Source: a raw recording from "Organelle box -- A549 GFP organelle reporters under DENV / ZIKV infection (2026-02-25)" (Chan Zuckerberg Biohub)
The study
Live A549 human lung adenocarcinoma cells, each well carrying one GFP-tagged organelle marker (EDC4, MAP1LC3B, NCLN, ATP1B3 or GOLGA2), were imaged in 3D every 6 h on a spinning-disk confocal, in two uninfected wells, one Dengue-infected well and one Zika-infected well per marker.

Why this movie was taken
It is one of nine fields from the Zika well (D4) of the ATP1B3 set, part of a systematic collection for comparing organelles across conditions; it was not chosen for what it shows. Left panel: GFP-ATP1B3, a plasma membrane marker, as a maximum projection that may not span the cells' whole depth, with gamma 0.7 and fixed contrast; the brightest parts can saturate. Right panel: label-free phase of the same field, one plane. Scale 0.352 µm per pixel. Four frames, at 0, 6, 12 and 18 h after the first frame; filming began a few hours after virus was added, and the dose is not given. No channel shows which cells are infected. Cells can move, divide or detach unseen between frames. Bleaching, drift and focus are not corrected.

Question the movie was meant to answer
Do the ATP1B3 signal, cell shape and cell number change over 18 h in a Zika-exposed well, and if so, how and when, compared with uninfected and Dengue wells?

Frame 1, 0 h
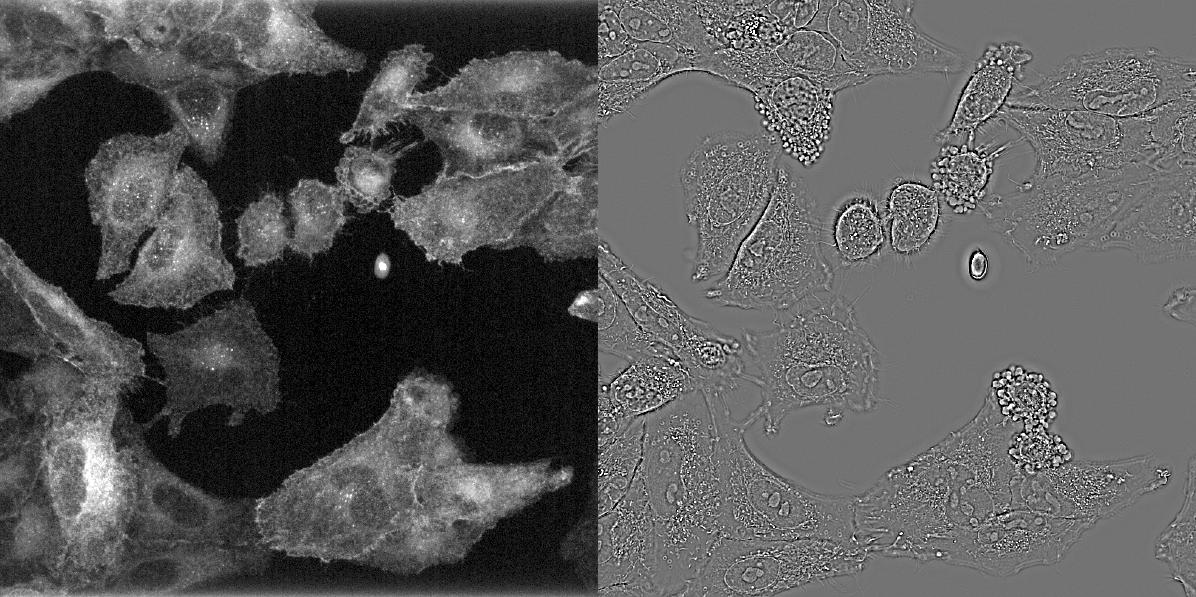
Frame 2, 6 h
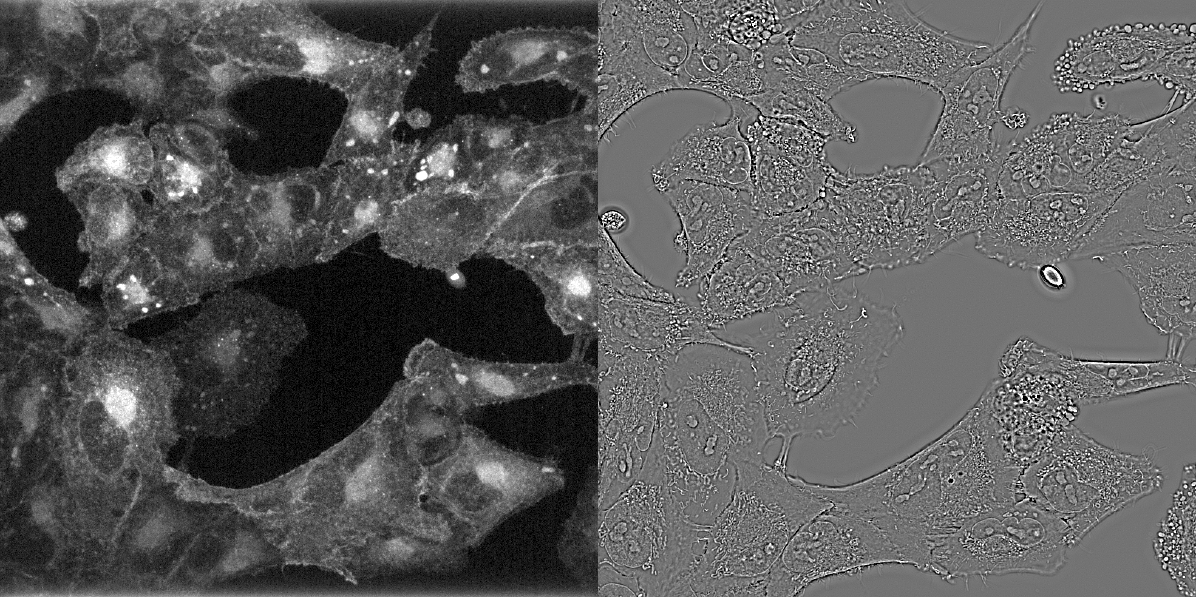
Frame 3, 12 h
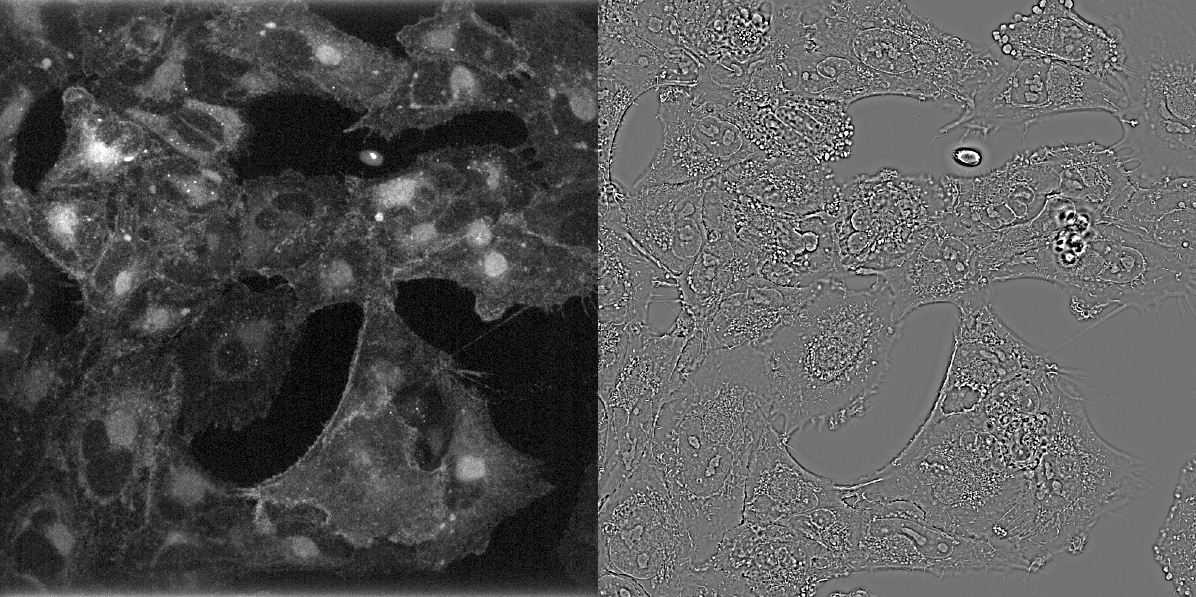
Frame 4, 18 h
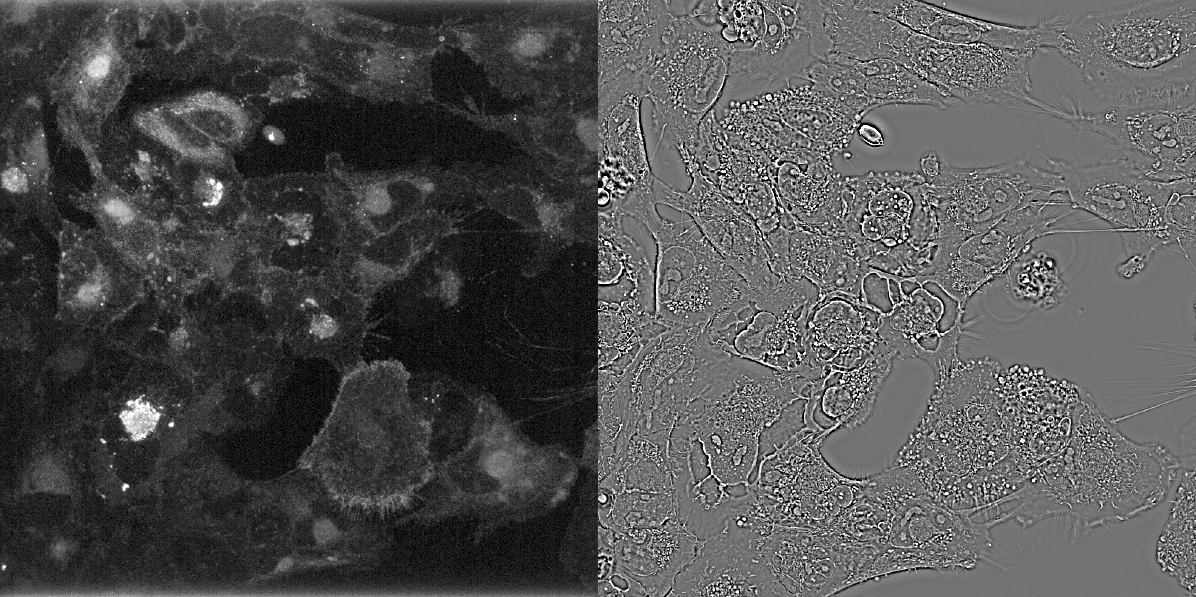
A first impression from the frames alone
ATP1B3 gathers into single, smooth, round juxtanuclear bodies before abnormal shapes become clear. Between 0 and 6 h the fine internal puncta give way to compact patches. By 12 h several patches are smooth, nearly spherical and single, sitting against the dark nucleus, and less like the ribbon or cluster of puncta expected of an ordinary Golgi pool. From other work, flaviviruses build compact juxtanuclear replication compartments from ER, and Na,K-ATPase beta subunits mature in the ER. ATP1B3 could therefore be held in remodelled ER, a compacted Golgi, a recycling compartment or an aggresome-like store of unassembled subunit. Earlier notes report the patches in two Zika fields and less often in uninfected ones. The redistribution could be an early, live, label-efficient sign of infection, but infection is not marked here.

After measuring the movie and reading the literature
Pump reporter forms tight patches beside nuclei
In two Zika-exposed fields of lung cells, a fluorescent sodium-pump subunit shows tight patches beside the nucleus by 12 hours (13 and 4 measured, against 0 or 1 in each of three uninfected fields), but part of this may be an ordinary internal pool uncovered as the surrounding signal fades, and neither virus nor the patch's membrane was stained.

No stain shows virus, ER or Golgi, and each virus has one well, so cause and mechanism are untested. A test I could run also narrows the claim: part of the effect may be unmasking.

The sodium pump's beta-3 subunit is made in the endoplasmic reticulum (ER) and should travel to the cell surface. In this Zika field GFP lies at cell edges and in a diffuse cloud near the nucleus at 0 h; by 6-12 h many cells show a tight patch against the nucleus, often with satellites. Compact bodies number 2, 6, 13, 11 over the four frames, 0, 1, 4, 3 in a second Zika field, 0, 4, 3, 3 in Dengue, and 0 or 1 per frame in three uninfected fields. In shuffled crops, imperfectly blind, distinct bodies were found at 12 h in 10 of 12 Zika, 3 of 6 Dengue and 0 of 18 uninfected.

Against this, a detector of absolute brightness finds no Zika excess. Median cell GFP halves in the main field, and subtracting half the median signal from uninfected frames makes compact spots appear: 3, 5, 2 at 12 h and 6, 6, 7 at 18 h. The second Zika field's raw counts do not exceed that; the main field's do. Treated alike, Zika keeps more bodies at 12 h (18 and 9) with sharper edges, but at 18 h the gap nearly closes (11 and 8). One cell matched by position shows a sharper patch at 12 h but no net gain of signal. So the pool looks more sharply confined; that more of it gathers is not shown.

The first reader's 'single' and 'spherical' fit only some bodies, and one neat sphere lies under debris. Unhealthy cells exist at 0 h, so 'before abnormal shapes' is not established. A maximum projection does not add up thickness, but partial depth could hide or reveal surface signal over a patch, and this cannot be excluded.

Zika is known to condense ER beside the nucleus: live imaging in HeLa shows clusters merging into 50-300 µm² compartments; five hand-picked bodies here measure 48-73 µm². Elsewhere 23% of cells have it at 12 h and 79% at 24 h, with Dengue slower and mostly ring-shaped forms. I infer that the reporter's ER pool is confined there, about 50%; a Golgi or recycling pool, unmasking alone, or a store of unassembled subunit remain open. What is left as new is only the reporter: no paper found places this protein there, and the archive reports no result.

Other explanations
1. Ordinary Golgi or recycling pool, compacted, or surface protein taken back in (about 20%). For: same seat; overall GFP falls. Against: nuclear-rim signal and large satellites; in published work the Golgi disperses around the Zika compartment.
2. Unmasking alone: the usual juxtanuclear pool, unchanged, seen more clearly as surface signal falls (about 17%). For: half-median subtraction gives 2-5 compact spots at 12 h and 6-7 at 18 h in uninfected fields; no absolute excess. Against: ZIKV_2 raw count 13 is above that; with equal treatment Zika keeps 18 and 9 and sharper edges at 12 h. It certainly contributes, and could explain ZIKV_0 raw counts entirely.
3. Aggresome-like or quality-control store of unassembled beta subunit (about 8%). For: unassembled subunits are retained in ER; bright irregular masses in sick cells at 18 h. Against: bodies also in spread, intact-looking cells. Could coexist with the leading reading.
4. Debris, rounded cells, partial-depth projection, defocus, or a well difference (about 5%). For: object y238, x477 in frame 3 lies under debris; one well per virus; phase in ZIKV_0 softens. Against: other bodies sit in flat cells with sharp edges; 0 h counts alike across wells (0-2).

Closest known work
Nearest: PMC10754076 (opened, passages): live ER reporter in Zika-infected HeLa cells; ER clusters grow, merge and converge into 50-300 µm² perinuclear compartments holding NS proteins and dsRNA. Same: place, size, satellites plus main body. Differs: ER reporter, verified infection, HeLa; ATP1B3 not in the passages read.
PMC8699624 (opened, passages): ER condenses into one juxtanuclear viroplasm in SNB19 cells, 23% at 12 hpi and 79% at 24 hpi, mostly toroidal, nucleus bean-shaped; Dengue slower. Differs: ER and viral stains, other cell line.
PMC13517270 (opened, passages): Zika NS3 alone forms a similar compartment recruiting ER and Golgi, spherical in 76%.
PMC11915877 (abstract only): JEV NS1 concentrates perinuclear ER.
PMC7363852 (opened, passages): Na/K-ATPase inhibitors block Zika; no beta-3 location in the passages read.
PMC8192048 (opened, passages): unassembled Na,K-ATPase subunits are retained in the ER. PMC7073107 (abstract only): hypercapnia retains the beta subunit in the ER. Neither is about virus.
Left as new: only that a Na,K-ATPase beta-3 reporter may show this compartment live. No paper found on ATP1B3 location in Zika or Dengue infection; the last search was refused.

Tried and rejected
Local-median detector: outlined cell margins, discarded. Half-maximum mask count: leaks along borders; up to 5 per frame in an uninfected field. Log-contrast spot count: sensitive to loss of surround, so not used as proof; 50% subtraction raises uninfected counts to as many as 27. Absolute-brightness detector: no Zika excess, which rejects the claim that more signal piles up. Plain dimming to 70% or 50% as an artefact: creates no spots, rejected. Hand-picked uninfected patches were not picked blind. Cell tracking over 6 h gaps limited to one cell matched by position.

